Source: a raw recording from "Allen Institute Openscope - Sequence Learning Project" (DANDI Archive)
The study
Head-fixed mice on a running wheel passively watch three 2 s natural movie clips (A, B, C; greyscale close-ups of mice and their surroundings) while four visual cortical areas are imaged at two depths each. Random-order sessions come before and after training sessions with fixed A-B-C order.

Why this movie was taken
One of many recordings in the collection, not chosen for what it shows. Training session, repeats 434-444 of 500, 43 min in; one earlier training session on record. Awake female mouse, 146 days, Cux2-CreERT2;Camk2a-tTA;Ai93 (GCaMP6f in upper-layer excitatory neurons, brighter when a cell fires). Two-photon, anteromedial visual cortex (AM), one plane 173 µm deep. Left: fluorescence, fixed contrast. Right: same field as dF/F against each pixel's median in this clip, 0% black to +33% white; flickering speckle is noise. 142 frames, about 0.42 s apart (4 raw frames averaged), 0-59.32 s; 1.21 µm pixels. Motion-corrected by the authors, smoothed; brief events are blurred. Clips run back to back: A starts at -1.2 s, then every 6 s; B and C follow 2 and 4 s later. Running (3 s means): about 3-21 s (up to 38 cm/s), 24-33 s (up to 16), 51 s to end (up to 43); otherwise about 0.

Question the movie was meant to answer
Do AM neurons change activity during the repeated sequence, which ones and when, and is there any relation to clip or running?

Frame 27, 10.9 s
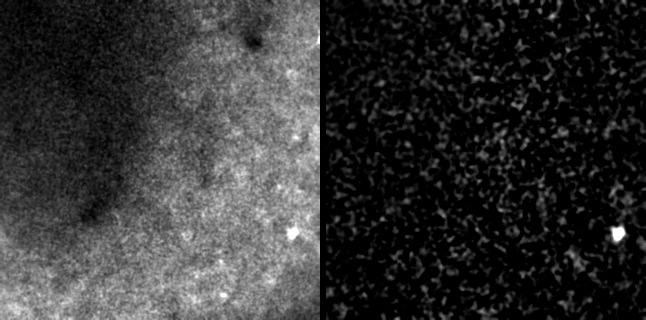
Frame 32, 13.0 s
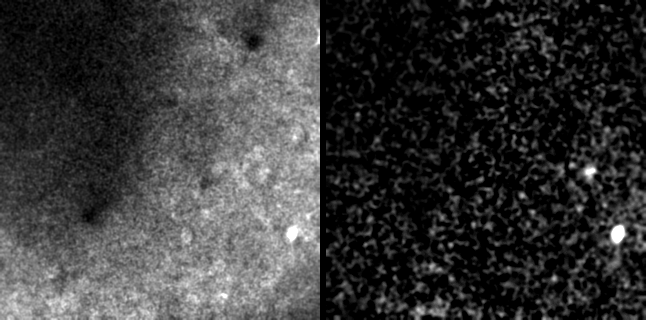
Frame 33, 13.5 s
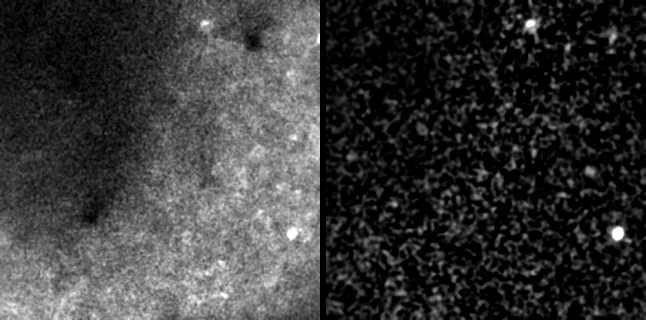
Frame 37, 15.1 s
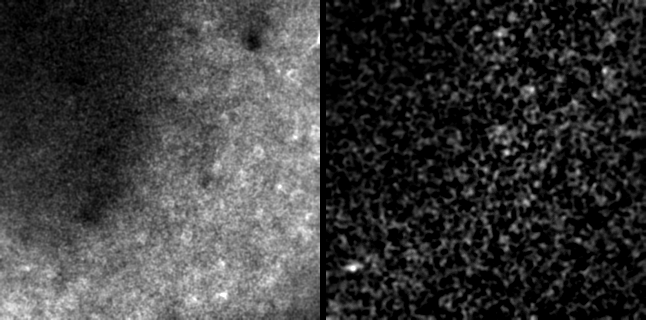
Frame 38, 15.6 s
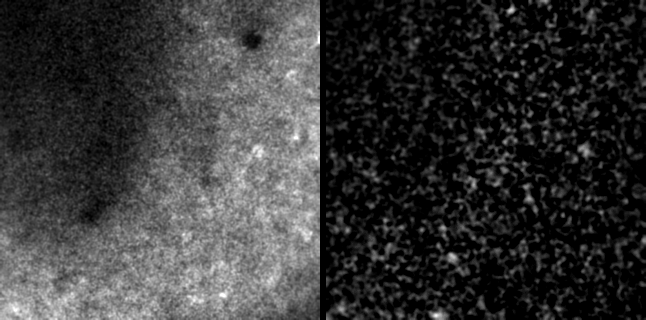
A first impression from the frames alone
Margin neuron fires around C-to-A and A-to-B switches almost only while the mouse runs. Frames and notes: the same soma is bright at 10.5-11.4, 12.6-13.9, 16.4-17.2, 18.9-19.4, 28.6-29.4, 30.7-31.1, 54.7-55.5 and 58.9 s, with a moderate signal at 53.0 s. All are in running periods, and it is silent around every switch in the still period of about 33-50 s. Some episodes begin before the switch (16.4 s, 54.7 s), so the new clip alone cannot have started them. Inference: running gates a response to late C or late A features, to expected change, or to the switch itself; rhythmic bursting in the running state is an alternative. It skips some switches during slow running, so speed may matter.

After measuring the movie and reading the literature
Neuron fires near clip switches, mostly while running
One cell in a mouse's higher visual cortex lit up close to the moments when one film clip gave way to the next, on two successive days, in 20 of 28 switches while the mouse ran but only 3 of 32 while it stood still.

The claim rests on one neuron in one mouse. The test that would separate its explanations, running during random-order or grey presentation, could not be made with the movies available.

At the lower right of this AM field one soma brightens by 20-46% or more in brief episodes. The reader's list is accurate: every episode is the same soma, well above noise, with flat surroundings. Of 13 peaks, 12 lie near a clip switch and 12 in running bins. The exception for running is at 1.26 s, while the mean speed is zero.

I found the same cell in the previous day's session. There it has events at 9 of 10 running switches and 2 of 20 still ones, both of these at the edge of a running bout. Together: 20 of 28 against 3 of 32. Because there are only a few bouts, shifting the speed record gives just p = 0.04 per movie. The peak phase taken from the first movie predicts the previous day (p = 0.0005, bouts rotated as blocks so that rhythm alone would not pass), from two bouts.

The reader's preference for C-to-A and A-to-B is not general. B-to-C is weaker in the main movie (2 of 6 switches; amplitude p = 0.037) but present at 4 of 4 running switches the day before, though two of those events are small.

The claim that firing begins before the switch holds for about half the events. Averaging four raw frames into 0.42 s, together with my rise estimate, moves apparent starts earlier by about 0.3-0.4 s. After allowing for this, 10 of 20 starts are still too early for a response to the new clip. A constant clock error of some tenths of a second is not excluded. The averaging could not have created the episodes, their place or their dependence on running. The chosen minute is an excerpt of a 500-repeat session, so how often this holds is unknown.

I favour a visual response to material near clip ends and beginnings, released by the running state (about 50%; inferred). Anticipation of the switch is about 20%, a running or bursting rhythm about 15%, and the switch transient about 12%. Locking to the 2 s cycle is not special in itself: other active cells show it, usually for one clip but sometimes across several.

Running modulation of AM upper-layer cells is known (PMC8967903; also PMC12796763), and pre-stimulus ramping without learning has been described (PMC10849505, PMC13496207). What remains new is a cell with running-dependent events at switches of all three clips on two days. All 500 repeats, and any running in this mouse's random-order sessions, would decide.

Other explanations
1. Anticipation or internal timing of the 2 s switch, gated by running (about 20%). For: about half the events (10 of 20) start earlier than a response to the new clip could read; all switch types engaged the day before. Against: the other half do not; B-to-C is weak in the main movie; already present in the first training session. Omission test not possible.

2. Intrinsic bursting or a running rhythm of about 2 s, aligned by chance (about 15%). For: previous-day peaks 2.10 s apart four times in a row; bout periods 2.04 and 1.92 s; main bouts poorly periodic. Against: phase re-established across bouts and days, but few bouts. Speed is given only as 3 s means, so running cycles cannot be checked.

3. Response to the switch transient, gated by running (about 12%). For: about half the events are compatible with it once the estimate's early bias is allowed for; all switch types on the previous day. Against: the early half.

4. Motion, focus, neuropil or processing artefact (about 3%). Against: one soma, flat ring, fixed place, two days; global brightness does not follow running (-0.03 and 0.04).

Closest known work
Nearest: PMC8967903 (Christensen and Pillow; passages opened). Allen data including AM and Cux2 mice: cells positively and negatively tuned to running in every area, more so during stimuli. Same: running modulation of AM upper-layer cells. Differs: the passages read do not follow a cell by clip-switch phase. Left as new: one AM cell, tracked over two days, whose running-dependent events cluster at switches of all three clips.

PMC12796763 (passages opened): locomotion enhances visual speed encoding in AM and PM. Same: running-dependent visual coding in AM. Differs: moving dots, spiking, no clip switches.

PMC10849505 (passages opened): V1 L2/3 sequence learning; omission-time activity, and ramping before the next sequence already present at baseline. Differs: V1, grey gaps, no running gate in the passages read.

PMC13496207 (passages opened): pre-stimulus ramping in visual cortex explained by intrinsic timing, not prediction. Differs: stationary platform, gaps between stimuli.

PMC8397750 (abstract only): episodic V1 responses to repeated movies, stable in time but not in gain over weeks. Differs: V1, running not mentioned in the abstract.

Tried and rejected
- C-to-A and A-to-B only: rejected; B-to-C events at 2 of 6 running switches in the main movie and 4 of 4 the day before.
- "All in running periods": narrowed; 22 of 25 peaks over both movies are in bins of at least 3 cm/s.
- A rise 0.3-0.7 s before most switches: my own reading of a check, withdrawn after simulating the estimator.
- The control cell (x 205, y 28) as proof of the clock: withdrawn. Its rise comes a median 0.4 s later than the margin cell's (p = 0.0005; same order under deconvolution), but its true latency is unknown, so a constant clock error of some tenths of a second is not excluded. A constant error would not spread the margin cell's own readings over 0.8 s or more within each movie.
- Population-wide switch response: not seen; 171 events of the previous day are spread over the cycle.
- Uniqueness of 2 s locking: rejected. Other cells with at least 5 events also have R above 0.75, many within one clip and several across clips, including some in random order with grey. Peak counts there can count one long event twice.

